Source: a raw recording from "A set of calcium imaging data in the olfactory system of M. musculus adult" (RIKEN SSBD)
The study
In vivo two-photon GCaMP imaging of the adult mouse olfactory system (sensory neuron cell bodies, their axon terminals in glomeruli, and mitral/tufted cells), comparing activity during nasal airflow and during odors at several dilutions.

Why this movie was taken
It is one of many trials, here benzaldehyde 1:100 (odor and dilution inferred from the file label) in a living, tracheotomized mouse. GCaMP3 (brighter when calcium rises) is in mitral/tufted cells, probably dendrites in glomeruli (inferred). Artificial sniffing, one cycle per 0.6 s (inferred). Odor lasts 12 s; its time is not recorded, and onset near 55 s is inferred from sampled trials of the series. Both panels show the same 441 x 24 µm strip. Top: fluorescence, gray. Bottom: dF/F against the 48-53 s mean; black no change, red +30%, yellow +80%, white +150% or more, blue -25%, cyan -50%; blurred by 4 µm. 274 frames, 0.102 s apart, each the mean of 3 scans, covering 48.0-75.8 s of an 81 s recording. No motion or bleaching correction.

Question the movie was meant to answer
Does the signal along the strip change around the odor period, and if so where, when and in which direction?

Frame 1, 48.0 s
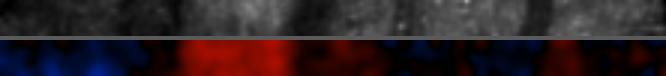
The strip probably crosses several glomeruli of the olfactory bulb, where mitral and tufted cells spread their apical dendritic tufts. In each glomerulus, axons of sensory neurons sharing one odorant receptor release glutamate onto those tufts, while periglomerular and other interneurons inhibit axons and dendrites. GCaMP3 brightens as calcium enters the active dendrites. Bright, finely textured neuropil domains are separated by dark gaps, probably unlabelled periglomerular cell bodies or vessels. Because the mouse is tracheotomized, air is drawn through its nose artificially, so the experiment can ask how benzaldehyde adds to, or suppresses, activity that airflow alone may drive; many sensory neurons are known to respond to airflow mechanically.

Odor is not expected yet, but the system is not silent. One domain, about 70 µm wide and so of glomerular size, stands nearly 20% above its own baseline mean across its whole width, and the rise stops at its borders. Its tufts therefore seem to share a common input, perhaps a sniff-locked or spontaneous burst; one frame cannot separate these. Its neighbours lie near baseline, with a slight dip in the dim neuropil on one side. Such confinement argues against movement of the whole tissue, which should affect many domains at once.

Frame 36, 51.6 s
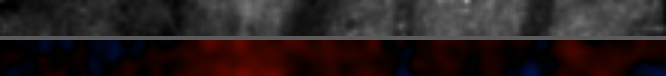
The glomerulus-sized domain is driven once per sniff, so its high signal at 48.0 s was one beat of an airflow rhythm and not an isolated burst. Its calcium swings between about 14% above and 13% below its mean every 0.60 s, and it does so in each of the six cycles seen so far without weakening. Each inhalation probably makes sensory axons release glutamate onto these tufts together, and calcium partly clears before the next. With no odor expected, mechanically sensitive axons are the likely source; in other recordings about half of glomeruli receive airflow-driven axon input [PMC13116878].

The narrow neighbouring domain follows the same rhythm at about half the size, roughly 6% either way, and peaks about 0.1 s earlier. The dim neuropil at one end and a broad domain beyond the narrow one swing by only 2-4%, in the opposite phase. The far end domain shows no clear rhythm. Each glomerulus thus seems to have its own preferred moment in the sniff, probably set by its receptor's input and by local inhibition. Such different timing argues against a shared movement of the tissue.

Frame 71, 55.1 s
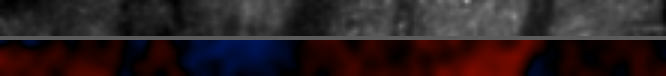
The airflow rhythm runs on unchanged until the last moment here, when the broad domain starts to leave it. The airflow-active domain keeps beating every 0.6 s, with peaks 10-14% above and troughs 13-15% below its mean, and its low at 55.0 s is simply the next trough. Its sensory drive has therefore not been lost, and nothing yet suggests inhibition. The narrow neighbour keeps its own beats, up to about 9%, still about 0.1 s ahead. The small opposite-phase swings of the dim end neuropil and the broad domain also persist, so the pre-odor state is a stable pattern of glomerulus-specific sniff timing.

At 55.1 s the broad domain reaches about 10% across its width, while it had stayed within about 5% of its mean in every earlier sniff. The dim neuropil at the opposite end rises about 5%, still within its usual range. This coincides with the inferred odor onset, so it may be the leading edge of benzaldehyde input, although one frame cannot show that. The airflow-active domain is at the same time just starting up from its trough, as its rhythm predicts.

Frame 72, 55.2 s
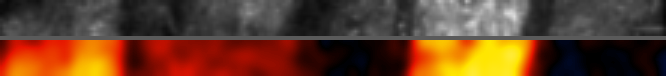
Two glomerulus-sized domains switch on strongly within about 0.1 s, the first change here far larger than the airflow rhythm. Tufts in the broad domain jump from about 10% to 70% above baseline, up to 90% in places, and the dim neuropil at the opposite end rises from about 5% to 50%. The broad domain had already left its usual range at 55.1 s, so that faint signal was probably the leading edge of this response. The thin strip of tufts next to the dim end domain also begins to rise, to nearly 20%.

The timing and size fit benzaldehyde reaching the nose: sensory axons with responsive receptors probably release glutamate together, and calcium enters the mitral/tufted dendrites as they depolarize and fire. The narrow domain and the far end domain stay near baseline, and the steep borders argue for glomerulus-specific input, with tissue movement an unlikely cause.

The airflow-active domain climbs from about 5% below to nearly 20% above its mean. Its next beat was due now, about 0.6 s after the last, and the peak is only slightly higher than before, so airflow could explain most of it without odor.

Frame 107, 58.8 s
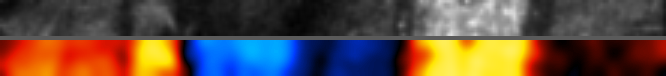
Benzaldehyde now drives glomeruli in opposite directions, and the airflow-active domain is first excited, then silenced. Its tufts climb to about 50% above their mean at 55.3-55.4 s, far beyond their 10-15% airflow beats, then fall to baseline by 55.8 s, about 25% below by 56.5 s and 33% below by 58.8 s. Their sniff rhythm vanishes too. This order suggests that odor first excites the glomerulus, perhaps through its own sensory axons, and inhibition by periglomerular, short-axon or granule cells then shuts the tufts down; failing axon input remains possible. The narrow neighbour gains up to 8%, then settles about 10% below, also without its rhythm.

The excited tufts pulse with every sniff. The broad domain reaches about 135% in the first sniff and roughly 170% in the next three, then eases to about 160%. The early-responding end domain peaks near 125% in the second sniff and falls to 80% by 58.4 s, which could reflect sensory adaptation or growing inhibition. The thin strip, probably a small glomerulus of its own, reaches about 77% at 55.6 s and 100% at 56.4 s, then keeps pulsing about half a sniff after the broad domain, as delayed input or inhibition could cause. The far end domain pulses weakly, up to about 20%, and fades.

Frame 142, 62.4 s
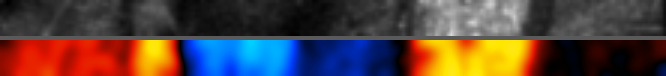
The odor response has settled into sniff-by-sniff pulses that weaken slowly while suppression holds. Peaks in the broad domain ease from about 153% above baseline at 59.0 s to 138% at 62.1 s, and its troughs from about 90% to 70%. Calcium thus partly clears between inhalations, and a low value at one moment is usually a trough and not lost drive. The thin strip's peaks slip from about 76% to 66%, while those of the early-responding end domain have nearly leveled off at 65-70%. Sensory adaptation probably contributes: in other work, habituation of mouse glomeruli to a 30 s odor arose in the sensory neurons, upstream of their terminals [PMC4585128]. Growing inhibition remains possible. Bleaching fits less well, because the far end domain keeps weak pulses of 6-9% without a matching loss.

The thin strip still peaks when the broad domain is at its trough, about 0.3 s later, so the two alternate within each sniff.

The airflow-active domain stays 33-36% below its mean and its narrow neighbour 10-12% below. Both swing by 1% or less with the sniff, compared with 13% and 6% before odor, so inhalation no longer reaches these tufts effectively. They may be near their calcium floor, held there by inhibition or by reduced sensory drive.

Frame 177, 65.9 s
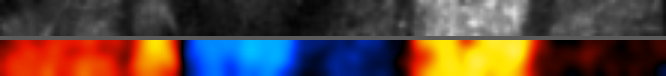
Excitation stops fading and becomes a steady train of sniff-locked pulses, while suppression holds. In every cycle tufts in the broad domain swing between about 70% and 132-135% above baseline, those in the early-responding end domain between about 30% and 70-75%, and those in the thin strip between about 40% and 61-66%. Adaptation has therefore probably reached a plateau, where each inhalation delivers about the same drive and calcium clears to the same depth before the next. Bleaching should have kept lowering the peaks.

The thin strip keeps peaking about half a sniff after the other two, so nearby glomeruli follow separate timing, probably set by different receptor inputs and local inhibition. The far end domain, near baseline between sniffs, takes weak pulses just after the broad domain's peaks, and these grow from about 7% to 10-14%, perhaps because its input strengthens or its inhibition eases.

The airflow-active domain stays 33-36% below its mean and its narrow neighbour about 11% below, with no more than a 1% sniff swing. Suppression has now lasted about ten seconds without visible relaxation, consistent with benzaldehyde still present.

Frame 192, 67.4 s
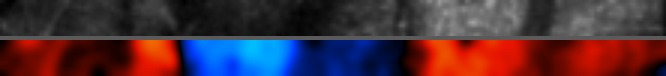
The excitation collapses in two glomeruli while suppression stays in place, as expected if benzaldehyde delivery ends near 67 s, 12 s after the inferred onset. The last full odor pulse peaks at 66.8 s, at about 127% above baseline in the broad domain and 73% in the early-responding end domain. The next is due near 67.4 s but does not come. The broad domain instead falls through its usual trough of about 70% at 67.1 s to 40% at 67.3 s and 32% at 67.4 s, and the end domain drops to about 10%. Sensory axons have probably stopped driving these tufts, and their calcium is clearing.

The thin strip takes a last pulse of about 57% at 67.1-67.2 s, half a sniff after the others as throughout the odor, then falls to about 35%. Its later decline therefore follows from its usual lag and needs no longer-lasting odor.

The far end domain stays near 16-18%, about 25% in its strongest part, where it used to fall back toward baseline between sniffs; released inhibition or an off response could do this. The airflow-active domain remains about 34% below its mean. Its suppression has not followed the falling excitation, but half a second is too short to tell lingering inhibition from residual odor.

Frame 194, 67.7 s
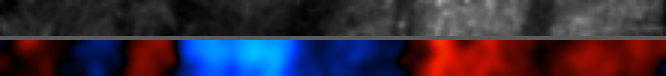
The excited tufts keep clearing calcium, and no new burst has followed although an inhalation was due near 67.4 s. The thin strip falls from about 35% above baseline to 20% at 67.6 s and 13% at 67.7 s, completing the decline that began after its own last, lagging pulse. The broad domain eases from about 32% to 20%, more slowly than in its preceding plunge, as expected when drive stops and calcium and GCaMP3 relax toward rest. One margin stays brighter than the rest, so its tufts are not all clearing equally.

In the early-responding end domain, the part nearest the thin strip slips about 7% below baseline, while the outer part stays slightly above. This could be post-odor inhibition or reduced airflow drive, but a sniff trough could be as deep. The far end domain eases from about 18% to 14%.

The airflow-active domain remains about 35% below its mean. Its suppression now outlasts most of the visible excitation, but only by about one sniff, too little to identify the cause.

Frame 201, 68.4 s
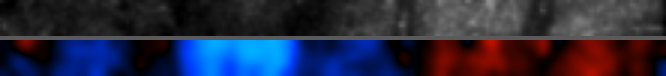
A small sniff-timed burst returns in the broad domain as the last odor-driven calcium drains. Its tufts reach a low of about 15% above baseline at 67.9 s, climb to about 27% at 68.1 s and fall to about 10% by 68.4 s. The peak comes 1.2 s, or two sniff cycles, after the last odor pulse, and its size exceeds this domain's pre-odor swing of about 2% either way. The thin strip makes a matching bump, from about 7% to 16% at 68.0 s, before reaching baseline. Inhalation therefore probably drives both again, whether through residual benzaldehyde or through airflow; the beat due near 67.4 s left no visible peak, perhaps because it was lost in the falling calcium.

In the early-responding end domain, the part nearest the thin strip stays 10-15% below baseline for a full sniff cycle. A simple sniff trough now explains this less well; post-odor inhibition or reduced airflow drive is more likely.

The airflow-active domain remains about 36% below its mean, and its narrow neighbour about 11% below. At least one sniff has passed without a visible rebound, so its airflow drive has not resumed, whether through lingering inhibition or weakened sensory input.

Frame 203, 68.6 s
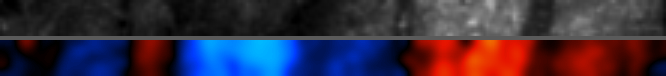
The broad domain starts a second post-odor burst, stronger than the one at 68.1 s and one sniff later. Its tufts sit near 10-13% above baseline through 68.5 s, then reach about 29% across nearly the whole width within 0.1 s, with about 36% in the core. The thin strip rises with it, from baseline to about 10%, so the strip now moves together with the broad domain, whereas during odor it lagged by half a sniff. A new sniff probably carries residual benzaldehyde to receptors feeding these two glomeruli, although airflow alone or rebound from inhibition could also contribute.

The far end domain changes little, from about 10% to 13%, and the early-responding end domain remains 10-15% below baseline in its inner part, so the drive is selective and tissue movement is unlikely.

The airflow-active domain stays about 36% below its mean. If a sniff has just arrived, it failed to re-excite these tufts, which favors continuing inhibition or reduced sensory input over missing airflow.

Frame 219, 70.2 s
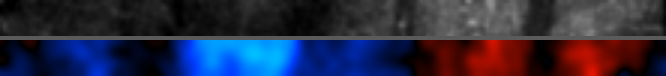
The broad domain is now driven rhythmically, so its burst at 68.6 s was one of a series. Its tufts peak near 40% above baseline at 68.7, 69.3 and 69.9 s, with nearly 50% in the core, and fall to about 13-16% between. Peaks 0.6 s apart match the sniff cycle, so sensory axons probably excite these tufts with each inhalation. Residual benzaldehyde or restored airflow drive could supply that input.

The early-responding end domain swings in step with it, from about 10% below baseline to 2-4% below, so weak sniff drive seems to reach that glomerulus too. The thin strip's matching bumps shrink to about 6%.

The far end domain stays raised by about 10-20%. Its strongest part reaches 28% when the broad domain is low at 69.0 s and 17% when it is high at 69.2 s, but the next swings are small. That hints at opposite timing, through delayed input or cross-inhibition, without establishing it.

The airflow-active domain stays 36-37% below its mean through at least two cycles, without the 13% rhythm it had before odor. Its silence is thus specific to that glomerulus's circuit or receptor input.

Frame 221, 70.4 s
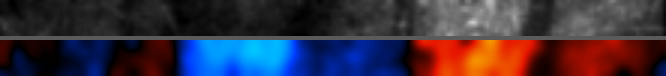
The broad domain takes its next burst on schedule, which strengthens the case that each sniff drives its tufts. From about 13% above baseline at 70.2 s, they reach 20% at 70.3 s and 38% at 70.4 s, with 47% in the core, roughly one sniff after the 69.9 s peak. Core and margins rise together in proportion, as expected if sensory axons release glutamate throughout the glomerulus at once and calcium enters the tufts over about 0.2 s. The bursts are not weakening, so a fading residue of benzaldehyde alone explains them less well; restored airflow drive or rebound excitability may contribute.

The thin strip rises with it, from baseline to about 7%, and the early-responding end domain recovers from about 9% to 3% below baseline. These glomeruli thus share the sniff timing of the broad domain, though far more weakly. The far end domain stays near 13-14%, so it takes no visible part in this burst.

The airflow-active domain stays about 36% below its mean, so another sniff apparently fails to re-excite it.

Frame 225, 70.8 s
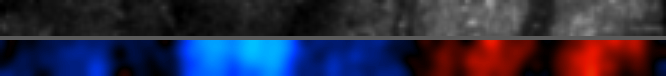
The broad domain's sniff burst ends as the far end domain's strongest part brightens, a sign that the two may be active at different moments of the sniff. Tufts in the broad domain peak near 70.5 s at about 40%, with about 50% in the core, then fall to about 13% (core 20%) by 70.8 s. They took about 0.3 s to rise from their last trough and take as long to fall, so GCaMP3 shows a smooth rise and fall, within which a brief volley of synaptic input may be hidden.

The far end domain dips to about 12% at 70.6 s, then climbs to about 17%, its strongest part from 18% to 27%, roughly half a sniff after the other's peak. Its axons may receive later input, or it may escape inhibition as its neighbour quiets; timing alone cannot decide.

The thin strip and the early-responding end domain drift down with the broad domain, the latter to about 9% below baseline. The airflow-active domain stays 36-38% below its mean in both phases, so its suppression does not visibly follow the sniff.

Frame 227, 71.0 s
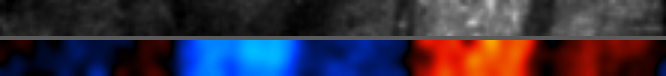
The broad domain starts another burst about 0.6 s after the last one, matching the sniff cycle and repeating the same sequence. Its tufts rise from about 13% above baseline to 22% at 70.9 s and 37% at 71.0 s, and the core, brighter throughout, from about 20% to 46%. The core's larger signal may reflect denser sensory axon input or more responsive tufts.

These bursts swing by about 25%, compared with 4-5% in this domain before odor, so a simple return of ordinary airflow drive no longer explains them well. Residual benzaldehyde or raised excitability after the odor is more likely.

The far end domain drops from about 17% to 12%, its strongest part from 27% to 20%, by 70.9 s, before its neighbour's main rise. That timing fits its own sniff-phased input better than inhibition triggered by that rise, though one cycle is weak evidence.

The thin strip rises faintly, to about 4%, and the early-responding end domain recovers from about 9% to 4% below baseline. The airflow-active domain again stays about 36% below its mean.

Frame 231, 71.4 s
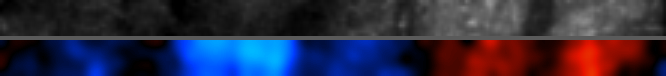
The broad domain and the strongest part of the far end domain trade places again, so their opposite timing holds over another full sniff. Calcium in the broad domain stays near its peak, about 35%, through 71.1 s, then clears to about 25% above baseline by 71.2 s and 12% by 71.4 s, with about 17% in the core. The far end domain climbs from about 11% to 18%, and its strongest part from 17% to about 30%.

That climb takes about 0.3 s, much like the rise of the broad domain's own bursts. A faint rise is already present at 71.1 s, before the broad domain falls, which slightly favors delayed sniff input over release from inhibition. Most of the gain, however, accompanies that fall, so release could still add to it.

The thin strip's small rise fades to just below baseline by 71.3-71.4 s, and the early-responding end domain slips back with it. The airflow-active domain remains 35-37% below its mean, with no sniff-locked change.

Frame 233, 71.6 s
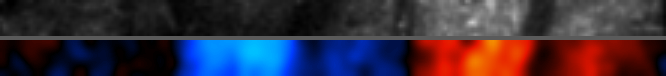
The broad domain takes another sniff-timed burst, again about 0.6 s after the last, so its rhythm persists more than 4 s after the probable end of odor. Its tufts climb from about 12% above baseline to 20% at 71.5 s and 34% at 71.6 s, and the core from about 17% to 27% and 43%. Core and margins gain in the same proportion at each step, so the whole glomerulus probably receives its input at once, with a stronger response in the core.

The far end domain again begins to fall before its neighbour's main rise, its strongest part from about 30% to 25%. This favors its own sniff-phased input over inhibition triggered by that rise, although the fall is small.

The inner part of the early-responding end domain recovers from about 12% to 4% below baseline. It has risen with each of the last several bursts, so weak sniff-locked drive has probably returned to this glomerulus while its average stays below baseline. The airflow-active domain remains about 36% below its mean.

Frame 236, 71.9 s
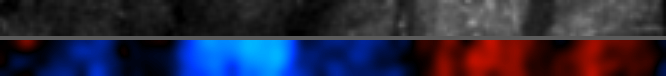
The broad domain's tufts finish another sniff-timed burst, and their peaks have begun to shrink. This one reaches about 34% above baseline, compared with 37% one sniff before and 40% in the four before that, then falls to about 23% at 71.8 s and 14% by 71.9 s, with about 19% in the core. Less sensory drive from a waning odor residue, or fading excitability, could explain the decline.

The far end domain falls to about 10% at 71.8 s, with 18% in its strongest part, and stays there at 71.9 s although its neighbour has lost more than half its signal. In the last two cycles it had brightened by this point. Release from its neighbour's inhibition is therefore not raising it promptly, and the alternation of the two glomeruli is not reliable from sniff to sniff.

The early-responding end domain slips back to about 7% below baseline, 13% in its inner part, repeating its fall as a burst ends. The airflow-active domain remains about 36% below its mean.

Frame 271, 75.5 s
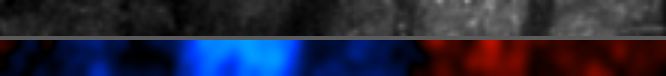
The odor's aftermath begins to fade: the broad domain's sniff bursts shrink, and the suppressed glomerulus shows a first, faint sign of its old rhythm. Bursts continue about every 0.6 s, peaking at about 33% above baseline at 72.2 s, 28% at 73.5 and 74.1 s, 27% at 74.7 s and 23% near 75.3 s. The burst due near 72.8 s almost fails, at about 15%, just after the tissue jolts briefly at 72.5 s; a disturbed breath could explain it. The domain then falls nearly to baseline at 73.2 s. Waning drive or excitability fits this decline.

The airflow-active domain, 36% below its mean before the jolt, lies about 33% below afterward. From 73.2 s it swings by about 2-3% with the sniff, low when the broad domain is high, the same relation as before odor. A small shift of the tissue could move the level, but it would not easily create that rhythm, so airflow drive may be returning weakly under lasting suppression.

The far end domain stays raised by 10-25%, without a fixed relation to its neighbour: it peaks in the broad domain's trough at 73.2 s but just before its bursts at 74.0 and 75.1 s. By 75.5 s it drops to about 7%. The early-responding end domain keeps swinging with the broad domain, between about 9% below and baseline.

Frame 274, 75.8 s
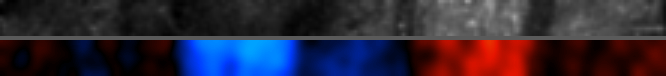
The broad domain still starts a sniff-timed burst at the end of the movie, probably more than 8 s after odor ended. Its tufts fall to about 6% above baseline at 75.6 s, hold near 9% at 75.7 s, then jump within 0.1 s to about 21%, with 26% in the core. The timing is one sniff after the burst near 75.3 s, so inhalation still drives them. The burst may still be rising, so its height cannot show whether the drive has weakened further.

The far end domain slips to about 2% by 75.7 s, its lowest since the odor excitation collapsed, and reaches only about 6% as its neighbour rises, so its late drive seems to be fading. The early-responding end domain returns from about 7% below baseline to baseline, in step with the broad domain.

The airflow-active domain stays 31-33% below its mean, well below even the 15% troughs of its airflow rhythm before odor. Its suppression outlasts everything recorded here, with at most a slight recovery, and how long it takes to lift and what maintains it remain unknown.

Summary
Sensory axons sharing a receptor excite mitral/tufted tufts in each glomerulus, interneurons restrain them, and GCaMP3 reports the resulting calcium. Before odor, one glomerulus-sized domain beats with every 0.6 s sniff, about 13% either side of its mean, probably driven by airflow; its narrow neighbour beats at half that size about 0.1 s earlier. At 55.2 s the broad domain and the early-responding end domain switch on within about 0.1 s, and a thin strip of tufts follows. All three pulse with each sniff, the strip half a sniff after the other two. The broad domain peaks near 170%, then weakens to a plateau of about 133% peaks and 70% troughs by 62.7 s. The airflow-active domain first bursts to about 50% at 55.3-55.4 s, then falls 33-36% below its mean by 58.8 s and loses its rhythm. The last odor pulse peaks at 66.8 s, and excitation collapses over the next second, as expected if benzaldehyde ended. The broad domain then bursts with nearly every sniff from 68.1 s to the end, at 40% at first and about 23% near 75.3 s. Suppression persists, easing slightly to about 32%.

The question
Yes: the signal changes in both directions, each confined to particular domains. Calcium rises in the broad domain, thin strip and early-responding end domain from 55.2 s until about 67.4 s. After a brief rise it falls in the airflow-active domain from 55.8 s through 75.8 s, and by about 11% in its narrow neighbour. The far end domain pulses weakly during odor and stays 10-25% raised for most of the time afterward. The movie answers where, when and in which direction clearly. Three other benzaldehyde trials of the series show the same onset, excitation, early burst then suppression, and late bursts, although in one the suppressed domain keeps a weaker rhythm and the narrow neighbour falls more. Whether benzaldehyde is the cause is answered only partly, because odor timing is inferred and no air-only trial was compared. Opposite signs and different sniff phases in adjacent domains argue against bleaching or whole-tissue movement.

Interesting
1. Airflow-driven beating is replaced by excitation followed by suppression that outlasts the odor by more than 8 s. The loss of a 13% rhythm is clear here, and focal drift would not easily cause it; a faint rhythm returns only after 73.2 s. Lasting inhibition or lost sensory drive could explain it. Record longer with air-only trials, image the axon terminals of the same glomerulus, and block GABA receptors.

2. After odor, the broad domain bursts at sniff intervals, with swings of about 25% compared with 4-5% before odor. Residual benzaldehyde or raised excitability could explain this. I am sure of the rhythm and its slow waning, unsure of the cause. Stop or retime the artificial sniffing after odor, and measure odor clearance with a photoionization detector.

3. The thin strip peaks half a sniff after the broad domain throughout the odor, but in step with it afterward. The phase difference is clear and recurs in the other trials; delayed input and inhibition timed by strongly driven neighbours are both possible. The far end domain's alternation with the broad domain after odor is weaker and lapses in some cycles. Record airflow and sniff phase, compare axon terminals with tufts, and silence one glomerulus.

